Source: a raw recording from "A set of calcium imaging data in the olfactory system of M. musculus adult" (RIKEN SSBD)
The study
The authors use in vivo two-photon GCaMP imaging at several levels of the adult mouse olfactory system to compare activity during nasal airflow (natural breathing, artificial sniffing or continuous flow) and during odors at several dilutions.

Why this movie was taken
It is one of many recordings of benzaldehyde and ethyl hexanoate mixtures under periodic or continuous airflow. Here the mixture is labelled EHXbz 1:10000 (proportions unknown) and the airflow is continuous (inferred from the label); the odor itself may be pulsed. The signal is from olfactory bulb mitral/tufted cells, inferred to be dendrites in glomeruli; GCaMP variant not recorded. Both panels show the same 509 x 24 µm strip. Top: gray fluorescence, lightly smoothed. Bottom: dF/F against the mean of 41-46 s, blurred: black no change, red +30%, yellow +80%, white +150% or more, blue -25%, cyan -50%. Frames are 0.106 s apart, each the mean of 3 scans, an excerpt (41.0-60.8 s) of a 315 s recording. Stimulus times are not recorded; first onset at about 48 s, of six presentations, is inferred from other trials. No motion or bleaching correction.

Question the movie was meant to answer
Does fluorescence along the strip change around the inferred odor time under continuous airflow, and if so where, when and in which direction?

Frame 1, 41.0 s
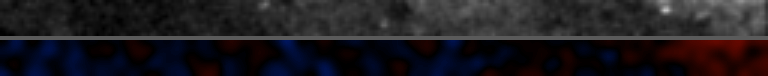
Mitral and tufted cells are the output neurons of the olfactory bulb. Each typically sends its apical dendrite into one glomerulus, where it receives glutamate from sensory axons that share one odorant receptor. Periglomerular and other local interneurons inhibit that input and the dendrites, so an odor can raise calcium in some glomeruli and lower it in others. GCaMP reports calcium entering the dendrites during synaptic drive and spiking, with a lag and a slow decay. Some olfactory sensory neurons also respond to air pressure, so airflow alone can drive the bulb; in rats, continuous nasal flow abolished the respiration-locked bulb rhythm [PMC3027679]. The experiment asks how the benzaldehyde and ethyl hexanoate mixture changes activity on top of that steady drive.

The dendrites are now in their pre-odor state, about 7 s before the inferred onset. Most of the strip holds resting calcium, with only weak, patchy deviations that are probably mostly noise. The neuropil at one end, next to a small bright spot, sits about 6% above its own 41-46 s average, up to 10% in patches; because the detector offset is included, such percentages understate the true changes, most in dim domains. That coherent patch probably reflects spontaneous or airflow-driven activity in one glomerulus, though a small tissue shift could mimic it. The baseline is therefore not silent everywhere.

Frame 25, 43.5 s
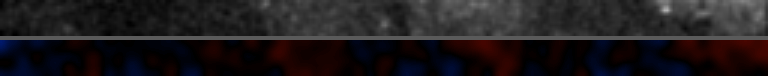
The output-neuron dendrites show ongoing, glomerulus-sized calcium fluctuations, with no sustained shift before the inferred odor. A brighter neuropil domain in mid-strip averages about 8% above baseline at 41.7 s, falls to 5-6% below it at 42.3-42.7 s, and is slightly above it again by 43.0-43.1 s. These swings largely stop at the domain's own borders, as expected if dendrites within one glomerulus share sensory input and local inhibition. Neighbouring domains do not simply follow: at 43.1 s the adjacent, dimmer one is about 6% low while this one is slightly raised, and the dimmer one then climbs to about 8% at 43.4 s on its own.

The end patch's early elevation was transient, gone by 41.3 s, and comes back briefly at 42.9 s and 43.4-43.5 s. The bright spots hold their lateral positions, which argues against sideways drift, though small depth movements could contribute. Probably spontaneous or residual airflow-related input drives these swings. An odor response will have to exceed or outlast them.

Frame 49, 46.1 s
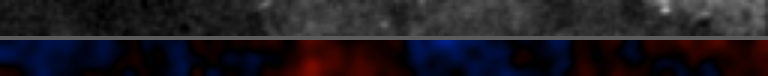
The output-neuron dendrites are still in their pre-odor state, and two adjacent glomerulus-sized domains in mid-strip now clearly rise and fall on their own schedules. The dimmer one climbs about 10% above baseline at 44.0-44.3 s, is about 5% below it at 44.7-44.8 s, hovers near or just below baseline, and is about 6% up again at 46.1 s. Its brighter neighbour peaks at 7-8% at 44.2 and 45.2 s and is about 4% low at 46.1 s. Their changes meet near a shared dark border, presumably where one glomerulus gives way to the next.

The two are opposite at 45.2 and 46.1 s, but rise together at 44.2 s and sink together at 45.9 s, so inhibition between them is not needed; separate, fluctuating sensory inputs explain this at least as well. A uniform depth shift fits poorly with opposite signs, though tissue tilt is not excluded. No positive swing outlasts about half a second, so the airflow-driven or spontaneous baseline remains unsettled but without a sustained rise.

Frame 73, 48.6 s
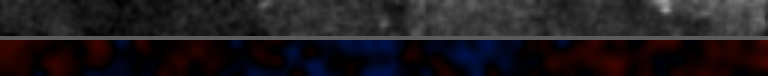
The output-neuron dendrites show no clear odor response by 48.6 s, about 0.6 s after the inferred onset. The two mid-strip domains keep fluctuating separately. The dimmer one loses its 46.1 s rise by 46.5 s and then sits mostly about 5% below baseline from 46.6 to 47.7 s, before returning to about baseline at 47.9-48.5 s. Its brighter neighbour climbs to roughly 10% above baseline at 46.9 s, dips about 4% below at 47.5 s, is raised by about 4-7% at 47.7-48.2 s and is slightly low at 48.6 s.

The dimmer domain's low phase begins and ends before the inferred onset, so odor-evoked inhibition cannot explain it on that timing. It spans both a rise and a fall of its neighbour, which weakens simple moment-to-moment inhibition from there; reduced sensory input or slower local inhibition could explain it. The neighbour's modest late rise resembles its earlier swings. Odor travel, synaptic delay and GCaMP lag could still postpone a response.

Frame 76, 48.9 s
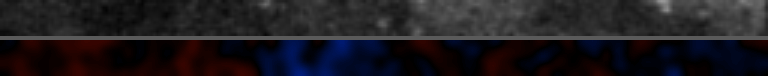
The output-neuron dendrites still show no convincing odor response about 0.9 s after the inferred onset. The brighter mid-strip domain is only about 3-5% above baseline at 48.7-48.8 s and back near baseline by 48.9 s. A change this small and quick is within the resting flicker, and GCaMP, whose signal usually decays over hundreds of milliseconds, would not follow it faithfully, so noise or slight tissue movement may contribute. The same caution applies to the end patch, whose 5% dip at 48.8 s has largely recovered one frame later.

The dimmer mid-strip domain is again low, by about 3-5% from 48.7 to 48.9 s. It was near baseline just before, so this is a new small dip and not an unbroken low phase. It falls after the inferred onset, but is no deeper than dips before it, so a lull in sensory input or local inhibition fits without any need for odor.

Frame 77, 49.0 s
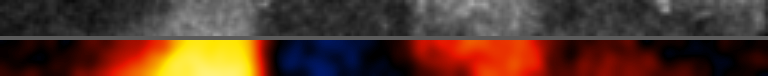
The output neurons now respond strongly, in the first change that clearly exceeds the baseline swings. Between 48.9 and 49.0 s, dendrites in a previously quiet, glomerulus-sized domain on the far side of the dimmer mid-strip domain jump from near baseline to roughly 80-105% above it. The brighter mid-strip domain starts to rise in the same frame, to about 20-40%, and the neuropil beyond it rises by about 10%. So abrupt a rise in several glomeruli suggests a synchronous volley of sensory input, probably odor reaching the epithelium about 1 s after the inferred onset. A change in airflow alone could also drive the bulb, but it would be expected to reach the end patch too, which follows periodic airflow in companion trials and does not move here.

The dimmer domain, lying between the two active ones, stays about 5% below baseline, no lower than before. Its receptor type probably gets little drive from this mixture; lateral inhibition holding it down is possible but not shown. The sharp border beside it and the unmoved bright spots argue against a tissue shift. Whether the response lasts is not yet known.

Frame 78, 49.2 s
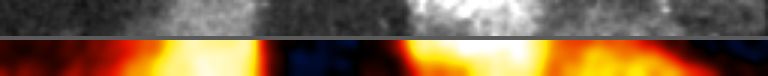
The odor-sized response is still building and spreading to more output neurons. Over this single frame interval, calcium in the first strongly active domain climbs further, to about 115-135% above baseline. The brighter mid-strip domain rises three- to fourfold, reaching about 65% to over 150%, and the neuropil beyond it goes from about 10% to about 30-75%. GCaMP is still climbing, so input and dendritic spiking probably continue. My earlier picture of a synchronous start now needs refining: onsets share a frame, but the first domain leads in its relative rise and the neuropil beyond the brighter domain lags. Receptor types with higher sensitivity or stronger input could produce that stagger, as could local feedforward inhibition.

The dimmer domain between them does not rise; its small dip has gone and it averages near baseline, with only patches slightly low. Scattered light or blur from its neighbours may hide some suppression, but deepening lateral inhibition gains no support. The end patch also stays near baseline, so recruitment remains selective.

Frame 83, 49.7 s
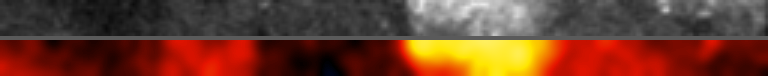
The output neurons' first odor-sized response peaks and splits into glomerulus-specific time courses. The first active domain is already falling by 49.4 s and drops to about 25% above baseline by 49.7 s. The neuropil beyond the brighter domain peaks later, at 49.3-49.4 s, then falls as far. Calcium clearance after a brief volley fits these falls, with receptor adaptation, local inhibition or a pulsed odor as possible reasons why drive ends despite continuous flow. The brighter domain falls from an average near 130% to about 63% at 49.6 s and then turns up to about 78% at 49.7 s, while the first domain is still falling, so its input is already returning.

The dimmer domain finally rises, to about 15-20% at 49.4-49.5 s, before returning toward baseline. The far end of the strip and the end patch rise by similar amounts around the same time. Because the dimmer domain peaks after its neighbours, their scattered light alone explains it poorly; weak late input or release from inhibition could, as could a shared depth or brightness change. Bright structures in the end patch stand out at 49.6-49.7 s as its neuropil brightens, which could be their own calcium or slight depth movement, so these small rises remain uncertain.

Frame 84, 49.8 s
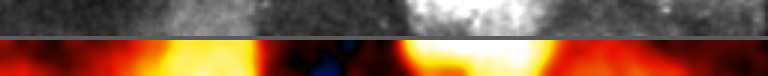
The output neurons receive a second strong drive before the first response has fully decayed. Within this one frame interval, dendrites in the first active domain jump from about 25% to about 90-115% above baseline. The brighter domain, which had already turned upward one frame earlier, climbs from about 80% to 120% on average and over 150% in places, and the neuropil beyond it has barely started, at about 15-40%. The jump comes about 0.7 s after the 49.0 s onset, as a renewed volley from the same sensory axons would, but this time the brighter domain starts first. Receptor adaptation therefore did not end the first response. Pulsed or uneven odor delivery is a good candidate, and a bulbar circuit rhythm is possible. Residual breathing could also gate odor access, but the two strongly driven domains showed no clear breathing-like rhythm before the odor. One repeat does not establish a rhythm.

The dimmer domain again fails to join, staying near baseline. Weak input, perhaps with local inhibition, fits. The first domain's rise grades into neuropil on its other side, possibly weaker recruitment or blur.

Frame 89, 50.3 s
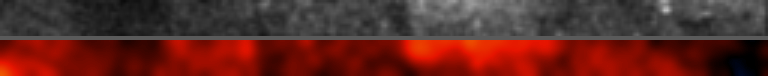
The second volley runs its course in about half a second, recruiting the output neurons in a changed order. The brighter domain had turned up first, the first active domain follows and peaks at 49.9 s, around 120-145% above baseline, as high as in the first volley. The neuropil beyond the brighter domain again lags, jumping to about 80-90% at 49.9-50.0 s, so its delay now looks like a property of its input or local circuit, whereas the lead of the first domain does not repeat. All three then fall together to roughly 15-25% by 50.3 s, consistent with sensory drive stopping and calcium being cleared. The brighter domain does not turn up again as it did at 49.7 s, so its input probably ends more completely. Two brief pulses fit an odor supply that comes and goes, without showing what gates it.

The far end of the strip, beyond the first domain, stays raised by about 17-22% through the whole fall, so weak input may last longer there. The dimmer domain again rises late, to about 13% at 50.2-50.3 s, while its neighbours fall. Scattered light alone explains that poorly. Weak delayed input or release from inhibition fits, but repeated depth movement remains possible.

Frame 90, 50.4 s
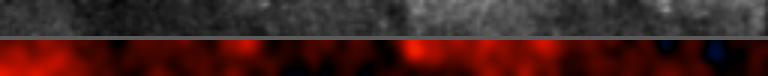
The output neurons are between volleys: sensory drive stays off in the strongly driven domains and dendritic calcium keeps clearing, with no third rise yet. Most of the first active domain falls from about 20% to about 5-10% above baseline, apart from a small patch near 15-20% beside the dimmer domain. That is below its trough of about 25% before the second volley, so less calcium is left over this time. The brighter domain retains about 10-20%, strongest along its border with the dimmer domain; slower clearance or weak remaining input could explain this.

The dimmer domain's late rise also fades to near baseline, making it as brief as after the first volley. The far end of the strip does not share the decline: it still sits about 17% above baseline, so the fall is not a uniform brightness change, and that neuropil either clears slowly or still receives weak input. If the drive repeats its roughly 0.7 s interval, another volley would be due near 50.5 s, a direct test of a rhythm.

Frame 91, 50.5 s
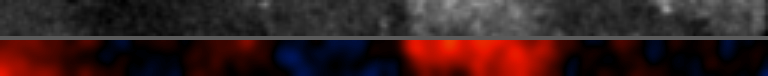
The output neurons now diverge. Dendrites in the brighter mid-strip domain regain some calcium, from about 16% to about 24% above baseline across most of its width, while the dimmer domain goes from slightly above baseline to slightly below it, with patches about 5% low. The change reverses at their shared border, so a uniform brightness change cannot explain it, although tissue tilt or noise could contribute.

This is not yet a convincing third volley. In both earlier ones the first active domain jumped strongly along with the brighter domain. Now it settles to near baseline, and the neuropil beyond the brighter domain does too; the far end of the strip is also falling, to about 10%. The brighter domain's rise is no larger than its pre-odor swings, although it starts from a higher level. It comes when a third volley would be due, so it could be weak renewed input that only this glomerulus still takes up. The dimmer domain's dip fits lateral inhibition or ordinary resting fluctuation, but one frame cannot tell these from flicker.

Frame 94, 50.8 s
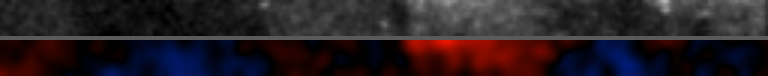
The third shared volley due near 50.5 s does not arrive, which weakens a continuing rhythm of about 0.7 s, although the end of the odor pulse could also explain it. Dendrites in the brighter domain stay raised by about 22-26% at 50.6-50.7 s, then fall to about 13% at 50.8 s. This was therefore a small, glomerulus-specific rebound, probably weak residual input or spontaneous drive, and not the start of a shared volley.

Two other responding areas instead begin to sink below rest. The first active domain goes from about baseline at 50.6 s to 5% below it at 50.8 s, and the neuropil beyond the brighter domain is 2-3% low. In the first domain this already exceeds any dip before the odor, so it is a real undershoot in the making. Inhibition outlasting the volleys, or loss of tonic airflow-driven sensory input, could produce it.

The dimmer domain's dip disappears by 50.6 s while its brighter neighbour is still raised, so that dip was probably flicker; lateral inhibition from this neighbour gains no support.

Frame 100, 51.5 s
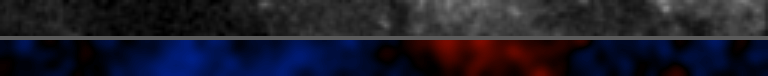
The output neurons stay between volleys: no shared calcium jump appears by 51.5 s, about 1.7 s after the second volley began. A steady rhythm of about 0.7 s is therefore unlikely unless the odor pulse has ended. The brighter domain holds about 10-13% above baseline and is near 7% at 51.5 s. I called its late rise a small rebound, but it now looks more like a lasting tail with a bump on it. It outlasts the quick falls elsewhere, so weak continuing input or prolonged dendritic depolarization fits better than calcium clearance alone.

The first active domain sinks steadily, from about 5% to 9% below baseline, so its undershoot is both sustained and still deepening. Lasting local inhibition or withdrawn tonic drive could explain it; in other work, calcium suppression in these cells was nearly always accompanied by reduced glutamate input [PMC8059884], which favours withdrawn drive. The dimmer domain hovers near baseline until 51.2 s, then falls to about 4-6% below from 51.3 s. This resembles its pre-odor dips, so odor need not be the cause. Uniform bleaching cannot explain such divergent levels.

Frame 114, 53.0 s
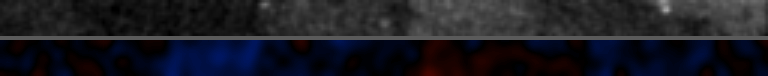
The output neurons stay quiet between volleys, with the shared odor-sized drive still absent more than 3 s after the second volley began. The brighter domain's calcium tail is fading slowly and unevenly, from about 10% above baseline to about 2% at 53.0 s. It briefly rises to about 13% at 51.6 s and to 8-10% at 52.6-52.8 s, but the end patch brightens at about those times too, so small tissue movement or brightness changes may contribute. Such a long tail still fits weak, dwindling input or slow dendritic recovery better than clearance alone.

The first active domain reaches its lowest level, about 8-10% below baseline from 51.5 to 52.9 s, and is 7% low at 53.0 s, making its undershoot over 2 s long. Neighbouring neuropil is only about 2-4% low, and by 53.0 s the deep part stops sharply at the border with the dimmer domain. That confinement argues for glomerulus-specific loss of tonic sensory drive or inhibition over strip-wide bleaching; slight drift could account for the shallow dip around it.

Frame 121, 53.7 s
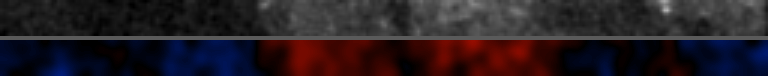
The output neurons stay outside the odor-sized state, but two glomeruli regain calcium in close sequence. The brighter domain's tail ends: it nears baseline by 53.1-53.2 s and dips to about 3% below at 53.3 s. It then recovers, reaching about 8% above baseline at 53.6 s and 10% at 53.7 s. The dimmer domain, 2-5% low until 53.6 s, jumps to about 9% above baseline by 53.7 s.

This is probably renewed spontaneous or airflow-related input to these two glomeruli: the rises match their pre-odor swings, and the odor-recruited first domain and the neuropil beyond the brighter one do not join. Their joint rise again argues against simple mutual inhibition. A strip-wide depth shift fits poorly, because the first domain stays about 6-7% low right up to its border with the dimmer domain. Its undershoot now nears 3 s, consistent with lost tonic drive or lasting inhibition.

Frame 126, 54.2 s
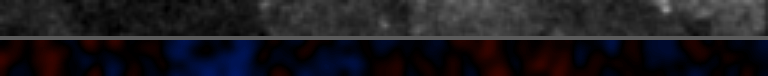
The two mid-strip glomeruli lose their shared calcium rise separately, which makes it a brief baseline-like swing and not the start of a new odor volley. The dimmer domain stays about 6-8% above baseline until 53.9 s, then drops to near baseline at 54.0 s. The brighter domain, which also rose first, holds about 10% until 54.0 s and fades to about 2% by 54.2 s. Input to the two glomeruli probably overlapped in time but was not shared. The dimmer domain's one-frame fall is fast for GCaMP, so noise or slight movement probably sharpens it.

The first odor-activated domain still sits about 5% below baseline, so its undershoot persists beyond 3 s but is about half its greatest depth. The neuropil on its far side, slightly low at 53.7 s, returns to around baseline at 54.1-54.2 s. The remaining deficit is therefore largely confined to the strongly driven glomerulus, favouring lost tonic drive or local inhibition there over wider drift.

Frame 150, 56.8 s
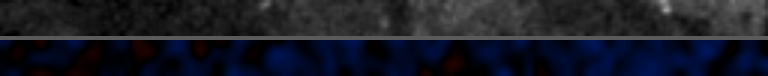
The output neurons remain outside the odor-sized state: no shared calcium jump is seen, about 7 s after the second volley began. What remains is baseline-like swings in two distant areas. The dimmer domain is about 6-8% below baseline at 55.0-55.2 s, about 5% above at 55.5-55.6 s and about 6% low again at 56.4 s, while the end patch does the reverse. Independent, fluctuating sensory inputs could do this. Direct mutual inhibition is less likely, because the brighter domain between them changes little and both areas are low at 54.7 and 56.8 s. Slight tissue tilt would also give opposite signs.

The first active domain's undershoot keeps shrinking, to about 2-4% below baseline, and is recovering without any step. By 56.8 s several other domains are 2-5% low as well, but those dips are within their resting swings and come and go, while the first domain has been low continuously. A slow, one-way recovery in the strongly driven glomerulus fits returning tonic drive or fading inhibition; progressive bleaching would not recover.

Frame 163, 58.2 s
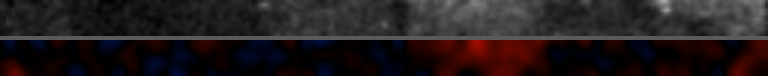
The output neurons remain outside the odor-sized state, but two neighbouring glomeruli show separate, baseline-like calcium swings. The dimmer domain jumps to about 10% above baseline at 57.0 s while the brighter one sits about 5% low. It is back near baseline by 57.2 s and 3-5% low at 57.6-57.9 s. The brighter domain then rises alone to about 8% at 58.2 s, and whether this lasts is not yet known. Both rises end near their own glomerular borders, so brief spontaneous or airflow-related input to each probably drives them; inhibition between them is possible but not needed. The dimmer domain's fall is fast for GCaMP, so slight movement or noise may sharpen it.

The first active domain, still about 3% low through 57.5 s, is around baseline from 57.6 s, so its undershoot is ending about 7 s after it began. The broad low at 56.8 s was also brief. Returning tonic drive or fading inhibition fits this recovery.

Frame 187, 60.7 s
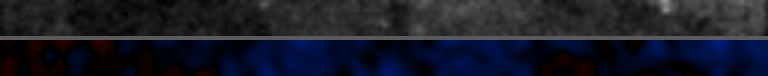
The output neurons end the excerpt in a baseline-like state, with no third odor-sized volley about 11 s after the second began. Dendrites in the brighter domain lose their 8% rise within two frames, dip to about 5% below baseline at 59.4-59.6 s and hover near or slightly below it afterwards. The 58.2 s rise was therefore another brief swing, probably from spontaneous or airflow-related input to that glomerulus. The dimmer domain dips separately by about 5% at 58.8-59.1 s.

The first active domain fluctuates within about 3% of baseline and is slightly raised at 59.8 s. Its undershoot has essentially gone, which fits returning tonic drive or fading inhibition better than bleaching. By 60.7 s the dimmer and brighter domains and the end patch are again about 5% low, as in several earlier dips; coinciding lulls in input or a small depth shift could do this.

The clear response thus remains two brief, glomerulus-selective volleys at 49.0 and 49.8 s, consistent with odor. Without recorded stimulus times, an airflow change is not fully excluded.

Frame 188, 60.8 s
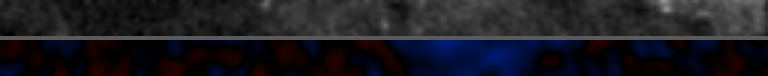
The output neurons stay in their baseline-like state, and the low seen at 60.7 s disappears within one frame except in the brighter mid-strip domain. The dimmer domain and the end patch return from about 5-6% below baseline to around it, and the first active domain stays near baseline. So quick a return in two distant areas fits noise, a small depth shift or a brightness change better than recovery from reduced tonic airflow drive.

Dendrites in the brighter domain remain about 6% low, and that deficit ends sharply at the border with the dimmer domain. This fits a glomerulus-specific lull in sensory input or local inhibition, of the same size as its pre-odor dips. A lasting after-effect of the odor is less likely, since this domain kept a positive tail after the volleys and has swung both ways since.

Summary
Mitral and tufted cells collect input from sensory axons in glomeruli, where local interneurons shape it; GCaMP reports the resulting dendritic calcium. From 41.0 to 48.9 s, individual glomerulus-sized domains fluctuated by about 5-10%, often independently. At 49.0 s one quiet domain jumped to about 90% above baseline and the brighter mid-strip domain to about 30%, while the dimmer domain between them stayed near rest. Calcium peaked around 49.2-49.4 s, at 150% or more in places, and fell as drive stopped. A second, equally strong volley recruited the same domains: the brighter one turned up at 49.7 s, the first at 49.8 s, and neighbouring neuropil again lagged. By 50.4 s the first domain had mostly cleared, but the brighter one kept a tail until about 53 s. The first domain sank below baseline from 50.7 s, reached about 10% below at 51.9-52.6 s and recovered gradually by about 57.6 s. Brief baseline-like swings, such as the shared rise at 53.7 s, continued to 60.8 s with no third shared volley. All percentages understate the true change because the detector offset was not removed.

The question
Partly answered. Fluorescence clearly changes: strong, glomerulus-selective increases begin at 49.0 s, about 1 s after the inferred onset, and return at 49.7-49.8 s. The 48.9 and 49.0 s frames show the onset, 49.2-49.4 s the peak, and 49.7-49.8 s the second rise. The first domain and the brighter mid-strip domain respond most, with adjoining neuropil later. The dimmer domain shows only small late rises. The main decrease is the first domain's later undershoot: at up to 10% against a resting variation of about 1%, it is well outside that domain's own baseline dips, and the same domain undershoots in the three companion trials. Odor is the likely cause. An airflow change alone fits less well, because the end patch follows airflow in the periodic trials but did not join at onset; without stimulus times or a clean-air trial it is not fully excluded.

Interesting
1. Two volleys occurred about 0.7 s apart despite continuous flow, and a second continuous-flow trial of the same odor pair shows a similar pair. The two strongly driven domains had no clear breathing-like rhythm before the odor, so pulsed or uneven odor delivery, or a bulbar circuit rhythm, is at least as likely as breathing gating odor access. The repeat is clear; its cause is uncertain. Record respiration and odor concentration at the nose.

2. Glomeruli differed in timing. Neuropil beyond the brighter domain lagged in both volleys, whereas the first domain led the first volley and the brighter domain the second. The far end of the strip was still raised about 17% at 50.4 s, when the first domain had mostly cleared. Receptor sensitivity or local inhibition could set these delays. I am fairly sure of the lag, less of the far-end response. Present each odorant alone at several dilutions, imaging axons and dendrites together.

3. The first domain undershot for about 7 s while the brighter one kept a positive tail. In the periodic trials the same domain also falls below rest and its sniff-locked modulation shrinks for a few seconds after the odor, which points to reduced airflow-driven activity and away from drift or bleaching. Whether sensory input falls or inhibition grows is open; in other work suppression of these cells mostly went with less glutamate input [PMC8059884]. Image glutamate and calcium together, with airflow-off trials and local GABA receptor block.

